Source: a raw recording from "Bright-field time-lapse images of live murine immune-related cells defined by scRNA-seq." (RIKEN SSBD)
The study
Single live mouse cells were filmed in bright field, then isolated by an automated cell picker and profiled by single-cell RNA sequencing, which gave each cell its type. One set covers three cell lines (T cell, leukemia, hematopoietic progenitor), apparently imaged as a mixture (inferred from the file name); another covers primary blood cells.

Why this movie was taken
It is one of many recordings in a collection that pairs label-free images of single cells with a sequencing-defined type; it was not chosen for any event. This cell was assigned to the T cell line. Greyscale transmitted light, Nikon Ti2-E inverted microscope, 20x objective, one focal plane; no fluorescent marker, so brightness is optical contrast and depends on focus. 30 frames, 1 min apart, 0 to 29 min. The field is a 32 x 32 µm crop, enlarged 4x from 100 x 100 pixels (0.08 µm per pixel as shown), so fine detail is interpolated. Contrast is fixed; no frames were dropped or averaged. The crop appears re-centred on the cell in each frame (inferred), so travel cannot be read. No treatment is recorded; medium, temperature and substrate are unknown.

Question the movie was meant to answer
What do the outline, size and internal texture of this cell look like over 29 min, and do they change?

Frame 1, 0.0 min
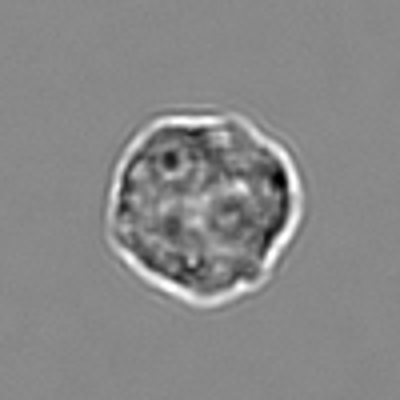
This is a single living mouse cell, later assigned by its RNA to a T cell line. A thin actomyosin cortex under the plasma membrane sets its outline: myosin tension rounds the cell up, while local actin assembly or membrane detachment lets parts of the edge push outward. Inside, T cells typically hold a large nucleus surrounded by a modest rim of cytoplasm with mitochondria, lysosomes and lipid droplets. The recording tests whether outline, size and texture stay steady over half an hour without any recorded stimulus, so that a label-free appearance can be paired with a transcriptome.

The cell is now about 15 µm across, roughly twice the width of a typical resting mouse T cell, which fits a growing, cycling line. It is rounded but not smooth: flattened stretches meet at blunt corners, and a small notch and bulge interrupt its lower right margin, suggesting a cortex under uneven tension or early protrusion. It has no long leading edge or tail, so it is not obviously polarised for crawling. The continuous border and richly granular interior suggest an intact cell. A compact dark body with a pale surround is probably a droplet or vesicle; rounder central patches could be nucleoli, but no nuclear boundary is clear in this single focal plane.

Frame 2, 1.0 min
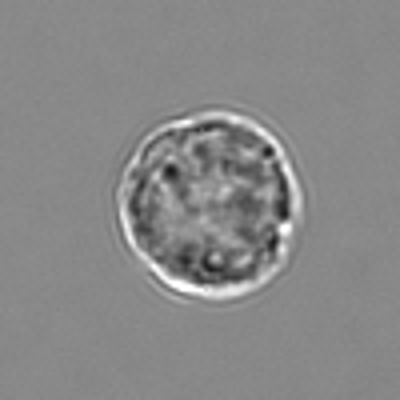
The cell has rounded up within a minute: the flat stretches and blunt corners have given way to a smoother, nearly circular outline, and the notch and bulge at its lower right have largely gone. Cortical actomyosin probably pulled these irregularities back in, so they were short-lived undulations rather than the start of a stable protrusion. The right margin still carries a small bright spot and an uneven stretch, perhaps a membrane fold or a small bleb. The outline looks a few percent narrower; a cell drawing into a taller, more spherical shape would look like this without losing volume, but tilt or focus could add to it.

The compact dark body persists in the upper left, consistent with a real droplet or vesicle. The rounder central patches did not keep their form, which weakens the nucleolus reading. Mobile organelles, cell rotation or a focus shift could each explain the rearranged texture. Rounding over one minute alone does not indicate mitosis.

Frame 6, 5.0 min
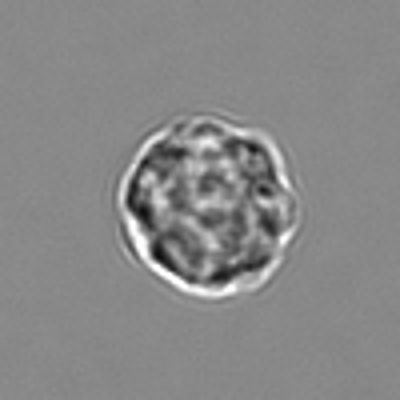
The cell keeps reshaping its edge, so the near-circle at 1 min was one phase of a fluctuating outline rather than lasting rounding. Within single minutes the margin becomes lobed, then squarish, then bluntly pointed, and now carries shallow bulges along its upper and right sides. Local actin-driven ruffling or small blebs, followed by actomyosin retraction, would suit this pace; the pale bulge on the right could be either, and one-minute sampling cannot separate them. No bulge grows into a lasting leading edge. Overall width stays near 14 to 15 µm, but the projected area is now about 7% below its 1 min value and about 15% below the opening one. A cortex gathering the cell into a thicker shape could do this without loss of volume, which one focal plane cannot measure.

At 3 min a smoother centre lay inside a granular rim, as expected for a large nucleus surrounded by cytoplasm, but this arrangement did not persist. The dark body was traceable in the upper left until 4 min, sometimes looking ring-like as focus or depth varied. A similar body now sits near the right margin; cell rotation could have carried it there, or it may be another vesicle.

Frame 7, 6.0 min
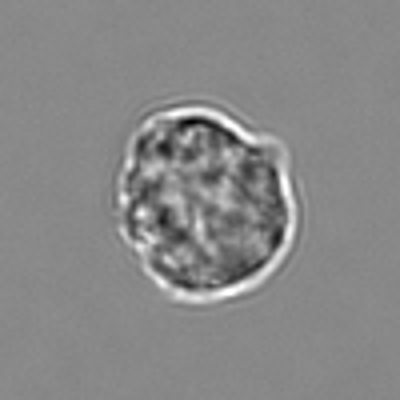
The cell has redistributed its edge activity within a minute. The bulges along its top have merged into a smooth arc and the right-hand one is gone, while a pale bulge about 3 µm wide now sits at the upper right beside a shallow indentation. Its clear, granule-poor interior fits a bleb, where membrane lifts off the cortex and cytosol fills in before organelles can follow, though a thin actin-filled ruffle could look similar. The left margin, smooth before, is now finely scalloped, as small folds or ruffles would make it. Width is nearly unchanged but height is about 1 µm greater, so the outline regains at least 10% in area within a minute; flattening or the new bulge could supply this without swelling.

Coarse granules now gather on the left, while the lower right is more evenly textured, perhaps because the nucleus lies there; no nuclear boundary confirms it. The dark body near the right margin can no longer be identified. Rotation of the whole cell could account for part of this rearrangement, including the bulge's new position.

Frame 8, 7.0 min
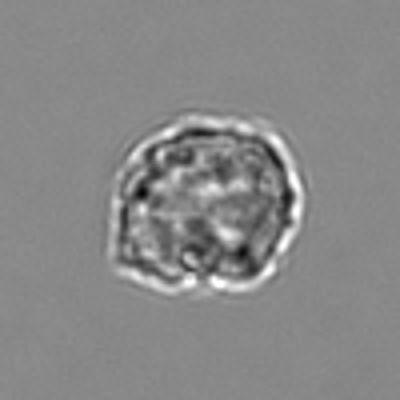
The cell has resolved the upper-right bulge and reshaped elsewhere: that margin is now a continuous arc, while the lower left is drawn into a blunt corner and the underside carries a narrow notch. A bleb re-covered by contractile cortex would retract within such a minute, as would a collapsing ruffle. The cell is now wider than tall, about 15.5 by 14 µm, reversing its proportions at 6 min. Similar overall size favours redistribution or rotation over swelling.

At the notch, the bright border breaks and a faint contour bridges the gap, so this may be a membrane fold or a small bleb beside pinched cortex. A ring-like body about 1.5 µm across lies just inside, perhaps a vesicle or the fold seen end-on; uptake is not shown. No matching indentation opposite suggests a cleavage furrow.

The scalloping has left the left margin, and the top and right are now gently wavy, so surface activity remains mobile, without a stable front. A dark body near the left edge cannot be securely matched to the earlier one.

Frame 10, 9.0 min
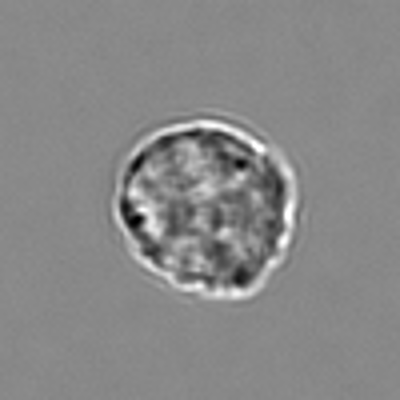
The cell has smoothed out the underside notch and the blunt lower-left corner. Both are gone by 8 min, as expected if cortical tension flattens a membrane fold or retracts a small bleb. The notch never deepened, which further weakens the furrow reading. The ring-like body beside it vanished with it, making a fold seen end-on more likely than a lasting vesicle, though a vesicle leaving focus is possible.

Surface activity then shifts again. At 8 min shallow dents divide the upper and right margins; by 9 min the top and left form a smooth arc, while the lower right is finely irregular and pushed into a blunt lobe, perhaps a ruffle or broad bleb. The cell is now about 14.5 µm both ways, so it rounded without clear swelling.

Between 7 and 8 min the cell probably turned as a whole, by about 15° counterclockwise. The interior pattern shifts together: a dark body on the left slides down along the margin while another at the lower right moves up, as bodies carried with the cell would. No such turn is evident from 8 to 9 min, when the left body slips a little further and one at the upper right holds its place. These are probably vesicles or droplets, and the later, separate movement fits local transport or reshaping.

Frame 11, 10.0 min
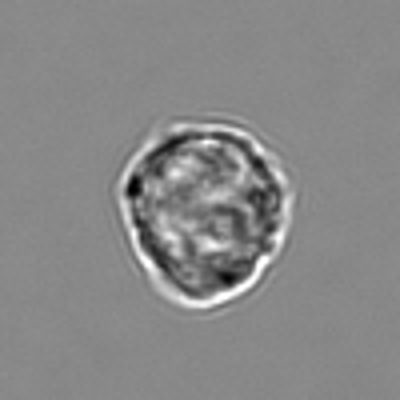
The cell has drawn its lower half into a blunt taper, replacing the broad lower-right lobe with a rounded tip at the bottom and straighter flanks. It is now about 14 µm wide and 15 µm tall, so contractile cortex probably redistributed its contents without clear swelling or shrinkage. A retracting lobe beside a new bulge would explain this, but so would a slight turn of the whole cell. The dark body on the left now lies about 2.5 µm higher, and the one near the lower edge has shifted slightly left. Both fit clockwise rotation, though by unequal amounts and with uncertain matches, so reshaping or organelle transport may contribute.

The fine irregularity along the underside has smoothed, while a small indentation remains at the lower right. The taper could resemble early polarisation, but one frame shows neither a persistent front nor a tail. A curved band has appeared right of centre; whether it is a nuclear fold or clustered organelles cannot be told at this focus.

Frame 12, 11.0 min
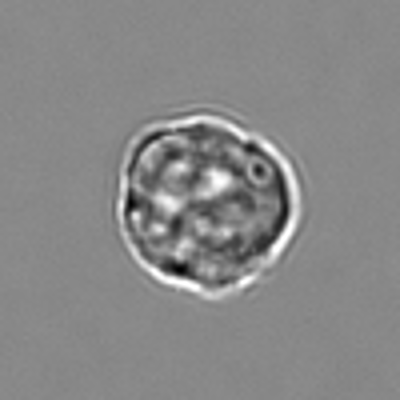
The cell has given up its lower taper within a minute and rounded out to about 14.5 µm both ways, so the taper was another passing shape and the case for early polarisation weakens. Only a small point remains on the underside. Its right side now swells in a smooth arc from a sharp indentation at the upper right, and the cytoplasm beneath is evenly textured and granule-poor. A broad bleb or lobe filled mainly with cytosol would suit this, with cortex still pinched at the indentation, but a turn bringing another side into profile could look similar.

A sharp ring about 2 µm across, with a dark centre, now lies just inside that indentation. It is probably a vesicle or droplet entering focus, perhaps the upper-right body seen earlier; its rim may be partly diffraction, and uptake is not shown. The dark bodies at the left and lower edges, if correctly matched, moved down and left respectively, which does not fit simple in-plane rotation and favours tilting, reshaping or independent transport.

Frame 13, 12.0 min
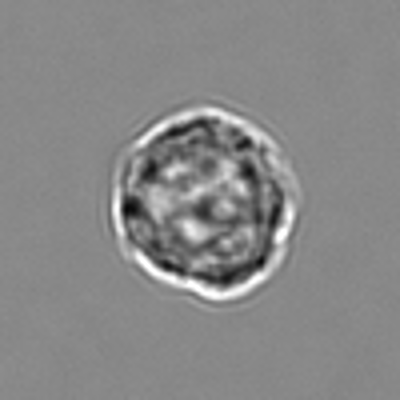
The cell has evened out its upper-right shoulder: the sharp indentation has filled in, leaving a continuous but faint, slightly frayed margin there. On the right, a dark contour now runs roughly parallel to the edge, 2 to 3 µm inside it. It could be the cortex left beneath a bleb, a membrane fold or the edge of the nucleus; a single focal plane cannot decide. The earlier evenly textured lobe is therefore not clearly a cytosol-filled bleb, and tilting of the cell remains a good alternative.

The left side meanwhile bows out shallowly between small steps in the border, probably another low bulge. The cell is about 14.5 µm wide and 15.5 µm tall, within its earlier fluctuation, so swelling is not established.

The sharp ring has gone. A dark spot about 1 µm inward could be the same vesicle out of focus. The dark body at the left edge barely moved while the lower one lost its identity, which argues against simple in-plane rotation.

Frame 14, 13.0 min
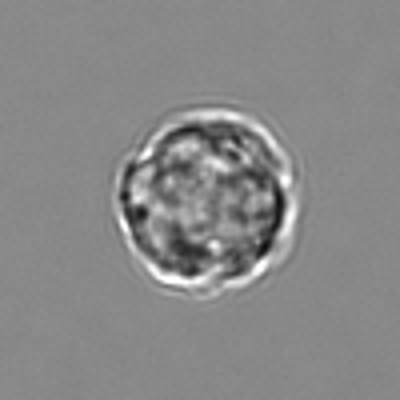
The cell has pulled its underside in and rounded to a little over 14 µm both ways, losing the extra height of 12 min. Contractile cortex could do this by redistributing the contents, so net shrinkage is not implied. A narrow notch now breaks the bottom border, with a faint contour bridging it, much as at 7 min; another membrane fold, or a small bleb beside pinched cortex, is likely. The top opposite stays smoothly arched, giving no support for a cleavage furrow.

The low bulge on the left has persisted, now set off above by a sharper step from which a thin dark line runs inward, probably folded membrane or cortex. Dark bodies lie within or beside the bulge, so it is not simply an organelle-free bleb.

The contour inside the right margin has lost its earlier course, weakening the case for a fixed nuclear edge. The centre is more finely and evenly textured, perhaps because the nucleus lies in focus, but no boundary confirms this. The left-hand dark body probably shifted about 1 µm inward.

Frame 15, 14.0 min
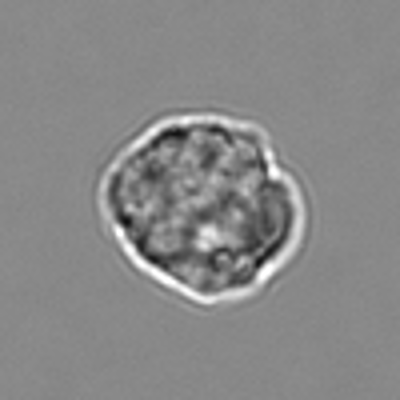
The cell has pushed out sideways and become angular, reaching about 16 by 15 µm from a little over 14 µm both ways. It is wider than at any earlier time, and its projected area rises by about 10% in the minute, back to that of the first frame. One frame does not establish swelling: partial flattening, lobes entering profile or a focus shift could all enlarge the outline without added volume.

The right flank now carries a smooth lobe about 3 µm deep, set off by a sharp cleft at the upper right. Its evenly textured, granule-poor interior and inner contour suit a broad bleb with older cortex beneath, or a ruffle or fold. It resembles the lobe at 11 min, so this flank may bulge repeatedly, if the cell has not turned.

The left-hand step has smoothed as that side bowed out, and the underside notch has given way to a blunt point, again without any furrow. A ring about 1.5 µm across lies above this point. With no notch beside it, a vesicle is more plausible here than at 7 min, though its origin is unknown.

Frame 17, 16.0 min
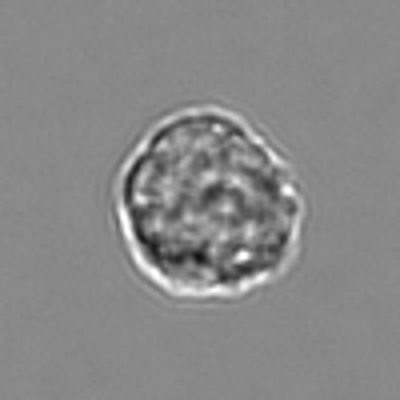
The cell has drawn in the sideways expansion of 14 min, returning to roughly 14.5 to 15 µm both ways, but not to its earlier size: the projected area is still several percent above that at 13 min. The bulge itself was therefore passing reshaping, while slight flattening or a focus change may have kept the outline larger; volume cannot be read. By 15 min the right-hand lobe and its cleft are gone and the underside point has flattened, as retraction by contractile cortex would do, although tilting could also take the lobe out of profile. The interior pattern turns slightly counterclockwise from 14 to 15 min, by about 7°, and the dark body on the left margin moves down the same way.

At 15 min a contour runs just inside the left margin, ending at a dark body and a small step; a minute later it has gone and that flank is a low bulge. Such contours now appear on different sides, favouring transient folds or cortex beneath shallow blebs over a fixed nuclear edge. The right margin becomes finely uneven and ends in a small, blunt point, again without a stable front.

A pale arc bounding a rounded area right of centre at 15 min might be part of the nuclear edge, but it breaks up by 16 min. The ring above the underside cannot be followed securely.

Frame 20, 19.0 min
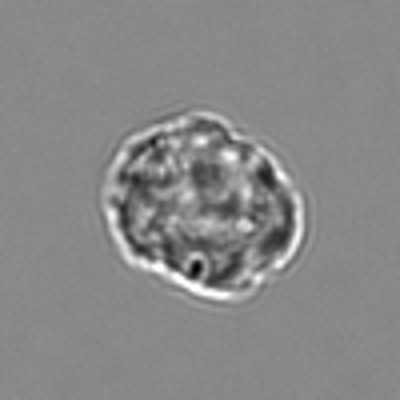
The cell keeps remodelling its edge, and it may also turn slightly. A compact dark body at the lower left margin can be followed from 17 to 19 min, moving about 1 and then 2 µm along the border toward the bottom. Over the same interval a dark body at the upper left probably shifts down the left side. A sharp bright granule appears at the lower right at 18 min, with no clear counterpart at 17 min, and moves up a little under 1 µm by 19 min. These directions fit a counterclockwise turn, of roughly 5 to 10° and then 10 to 20°, but the rest of the interior rearranges too much to show it turning as one, so local transport along a reshaping margin remains possible. Persistence of the lower body supports a real vesicle or droplet.

By 18 min the lower right has bulged into a lobe, set off by a cleft on the right and a bright fold underneath, probably a bleb or ruffle. It merges into a smooth right flank by 19 min, while a step appears near the top and the lower left flattens, more change than a turn alone explains. Width reaches nearly 16 µm, within the earlier range. A smoother centre at 18 min, possibly nucleus, is lost again by 19 min.

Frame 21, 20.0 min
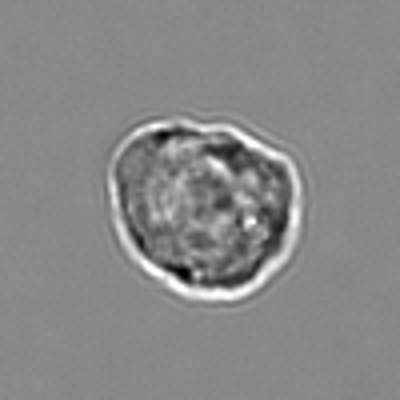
The cell has tightened its outline slightly, to about 15.5 by 14.5 µm. The step near the top has softened into a shallow dent, the upper right has flattened into a straight flank ending in a blunt corner, and the broken lower-right border has closed. Contractile cortex could smooth these folds, but the border is brighter and more even almost all round, so a small change in focus or height probably contributes.

The turn inferred up to 19 min does not clearly continue. The dark body at the underside, if it is the same one, slips back about 1 µm and loses its pale surround, while the bright granule right of centre barely moves. Tilting or local transport fits better.

Coarse granules now crowd the right side, and the left and centre are finer in texture, with a smooth, granule-poor upper left. A short bright streak lies between the two zones near the top. It might be part of a nuclear edge with organelles pushed to one side, or a membrane fold; no complete boundary decides.

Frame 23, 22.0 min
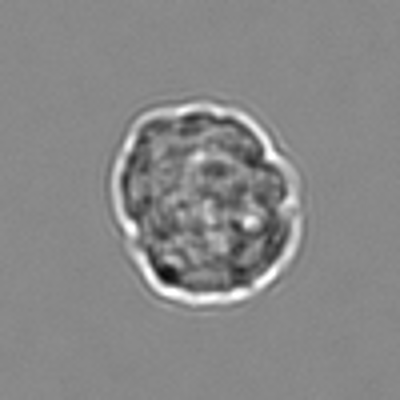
The cell turned slightly, then partly turned back, while its surface became more folded. From 20 to 21 min the lower-left dark body, the bright granule on the right and probably the dark body at the top all shifted clockwise, by roughly 10 to 30°. By 22 min the first two had swung partway back. Shared motion favours rocking of a weakly attached cell over independent transport, though unequal angles leave room for reshaping.

At 21 min the left flank flattened and the underside dented; a minute later the cell stretched to about 15 by 16 µm. Its right margin now bears a pale, low bulge between two indentations, with a dark contour beneath, probably a small bleb over older cortex or a fold. A notch also breaks the left border. Although indentations now lie on roughly opposite sides, they are shallow and the cell is not waisted, so a cleavage furrow is not supported.

The bright streak near the top has gone, arguing against a stable nuclear edge there.

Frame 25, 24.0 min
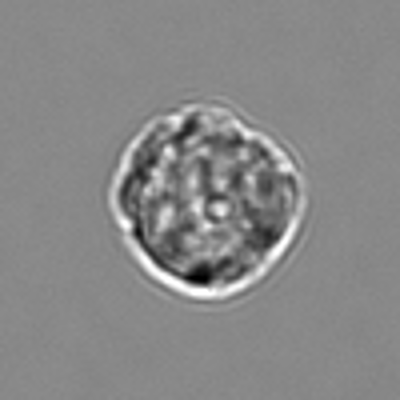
The cell has taken back the right-hand bulge and pushed out a new one at the top. By 23 min the right margin is a smooth arc, as expected if cortex re-forms and contracts under a bleb, although tilting could also hide it. By 24 min a cap about 4 µm wide rises at the top between a dark cleft and a shallow dent. Its pale, granule-poor interior suits another bleb or ruffle. A low bulge also sits above the left notch. Overall size stays near 15 to 16 µm, without clear swelling.

The dark body on the underside slides about 1 and then 1.5 µm counterclockwise, continuing the return swing. The bright granule, if correctly matched, instead moves inward about 1.5 µm per minute, appearing as a faint ring and then a sharp bright centre with a dark rim. Rotation in the plane would not carry it inward, so rolling, reshaping or vesicle transport must contribute. No opposed furrow or nuclear boundary appears.

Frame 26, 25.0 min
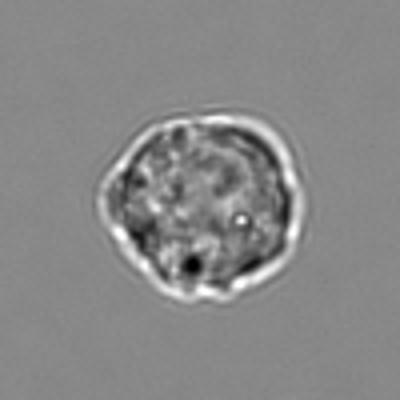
The cell has taken back the cap at the top and enlarged the low bulge on its left flank. The top is now a nearly smooth arc, while the left bulge spans about 5 µm of margin and has a granule-poor interior with a dark contour beneath. A bleb lifting off older cortex would suit this, though a ruffle or fold remains possible. Small dents now break the underside without any opposing furrow. The cell is about 16 by 15 µm, again without clear swelling.

The bright granule has moved back outward about 2 µm and sharpened, so its inward drift was not sustained. The dark body shifts only about 1 µm inward and becomes a compact, round spot, supporting a vesicle or droplet. Their unequal paths do not fit simple in-plane rotation; rolling, reshaping or local transport could contribute.

The centre is smoother, with a pale arc at its upper right and darker patches inside. This may be nucleus with nucleoli coming into focus, but the boundary is incomplete.

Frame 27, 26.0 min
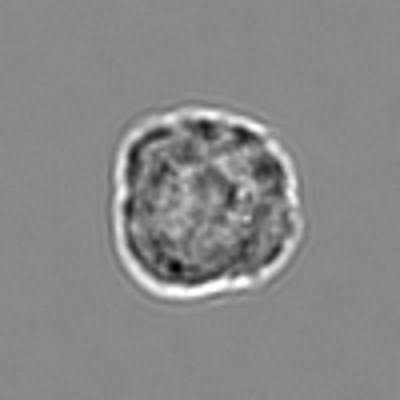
The cell has withdrawn the left-hand bulge within a minute, bringing its width back from about 16 to 15 µm while its height barely changes. Contractile cortex re-forming under a bleb would do this, although a slight roll could also take the bulge out of profile. Only a small notch marks that flank now. Activity has moved to the lower right, where the border breaks beside a small pale bulge, probably a new bleb or fold. The dents in the underside have merged into a shallow hollow, with no matching furrow opposite.

The dark body slides about 1.5 to 2 µm clockwise along the underside and looks smaller, while the bright granule, if it is the weaker spot in nearly the same place, hardly moves. Such unequal paths again point to rolling, reshaping or local transport rather than simple rotation.

The smooth centre and its pale arc have given way to finer granularity and an angular pale line, so the possible nuclear edge is not confirmed.

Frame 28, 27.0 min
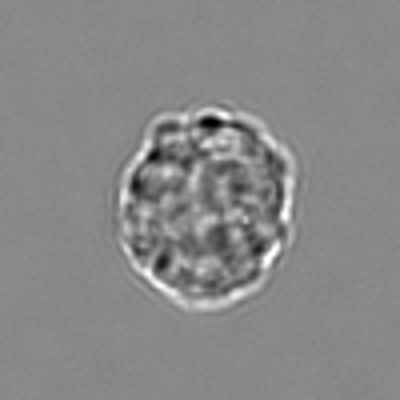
The cell has redistributed itself lengthwise, narrowing from about 15 to 14 µm while growing about 1 µm taller. The projected area barely changes, so contractile cortex squeezing the flanks while the ends give way fits better than swelling, though a slight roll could look the same. The hollow on the underside has filled into a smooth convex arc, and the left notch has gone.

The pale lower-right bulge has mostly withdrawn, leaving a small remnant above a short bright streak, probably a membrane fold. A new lobe about 3 µm wide rises at the upper left. Its interior is not clearly free of granules, so a bleb, ruffle or fold remains possible. Though roughly opposite each other, these irregularities do not form a waist.

The dark body slides about 1 µm clockwise while the bright granule stays put, again arguing against simple rotation. The interior is more coarsely mottled and the border thinner, so focus may contribute; no nuclear edge appears.

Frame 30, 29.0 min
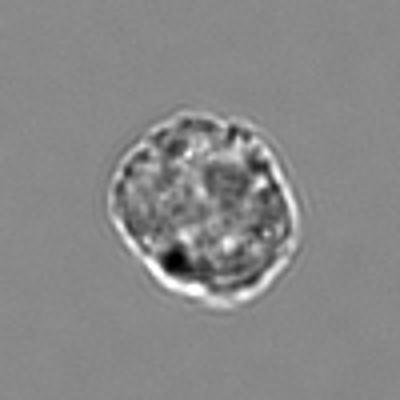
The cell bulges strongly, then smooths itself again. At 28 min its upper half is divided by clefts into three lobes, the largest about 6 µm wide and smooth, with a dark band beneath its edge. Broad blebbing or ruffling would suit this. By 29 min the lobes have flattened to a gently wavy margin with a small notch, probably through cortical contraction, though rolling or focus could contribute. Height rises from about 16 to 16.5 µm, then falls to 15.5 µm, while width increases to about 15 µm. A contour inside the lower right edge may be a fold or older cortex.

The dark body persists near the lower left margin and then moves inward by 1 to 1.5 µm. It looks larger and darker than at 27 min, but it was just as dark at 21 and 25 min, so this is probably its depth or focus rather than growth. The bright granule, if correctly matched, drifts outward.

Over 29 min, the outline and texture changed repeatedly, but the cell showed no lasting polarity, furrow or loss of its border. Its projected area averaged about 7 to 8% more from 14 min on than between 1 and 13 min, although it began equally large at 0 min. Flattening could produce this as well as added volume, so growth is not shown.

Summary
This T-line cell probably held its shape through a balance between cortical actomyosin, which pulls the surface round, and local pushing, by actin assembly or by membrane lifting off the cortex. That mechanism is known from other cells and was not labelled here. The movie shows an edge that never settled but kept returning to a rounded form. Blunt corners at 0 min smoothed by 1 min; lobes and folds then appeared and vanished on different sides, usually within one to two minutes, the time in which blebs of other cells retract (1–2 min, PMC4632591). Examples are the upper-right bulge at 6 min, the deep right-hand lobe at 14 min (gone by 15), the top cap at 24 min and the three-lobed upper half at 28 min, nearly flat by 29. Some low left-flank bulges lasted slightly longer. The interior turned together by about 15° at 7–8 min and probably again, in smaller or less certain steps, at 14–15 and 20–24 min; at most other times internal bodies moved separately. No lasting front, tail or furrow formed, and the border stayed continuous overall.

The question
The movie answers this partly. The outline is rounded but irregular and changed at almost every sampled minute (compare 0, 9, 14, 22 and 29 min). Each dimension stayed within about 14–16.5 µm. The projected area was not quite steady: it fell by about 15% from 0 to 5 min, rose about 10% at 14 min, and from then on averaged 7 to 8% more than at 1–13 min, ending close to or slightly below its opening value. Two other T-line cells in the collection held their area to within about 1.5% between the same intervals, so the shift belongs to this cell, but flattening or focus could cause it as well as added volume; internal contrast tended to be lower when the outline was larger. The texture is granular and repeatedly rearranged, with a few compact dark bodies and bright granules traceable for several minutes (17–29 min for the most persistent dark body, if correctly matched). One focal plane cannot separate volume from height, or rearrangement from rolling and focus. The nucleus was never securely outlined, despite smoother centres at 3, 18 and 25 min.

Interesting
1. The cell bulged and recovered repeatedly on different sides, without recorded stimulation. Not every cell of the line does this: one other became almost perfectly round within a few minutes and stayed so, with edge movements several times smaller, while another bulged more moderately. The difference could lie in adhesion, cell-cycle stage, cortical tension or early stress. I am sure of the shape changes, unsure of the mechanism. Imaging F-actin and membrane every second or two, with ROCK, myosin or Arp2/3 inhibition and a viability dye, would test it.

2. A compact dark body stayed near the lower left or bottom margin from 17 min. Its apparent size and darkness rose and fell (small at 27 min, large at 29 min, but equally dark at 21 and 25 min), so it was probably moving through focus rather than growing. It may be a lipid droplet, lysosome or other vesicle; a similar body persisted in another T-line cell. Identity over time is moderately certain, its nature unknown. Lipid and lysosome dyes with z-stacks would decide.

3. The cell appeared to rock, most clearly by about 15° counterclockwise at 7–8 min and less certainly back and forth at 20–24 min; a turn at 17–19 min rests on a few bodies and is not borne out by the rest of the interior. Rocking could mean weak adhesion, with fluid flow or its own bulging turning it. I am moderately sure for 7–8 min, less for the others. Tracking surface beads in 3D on adhesive and non-adhesive substrates, in still medium, would test it.

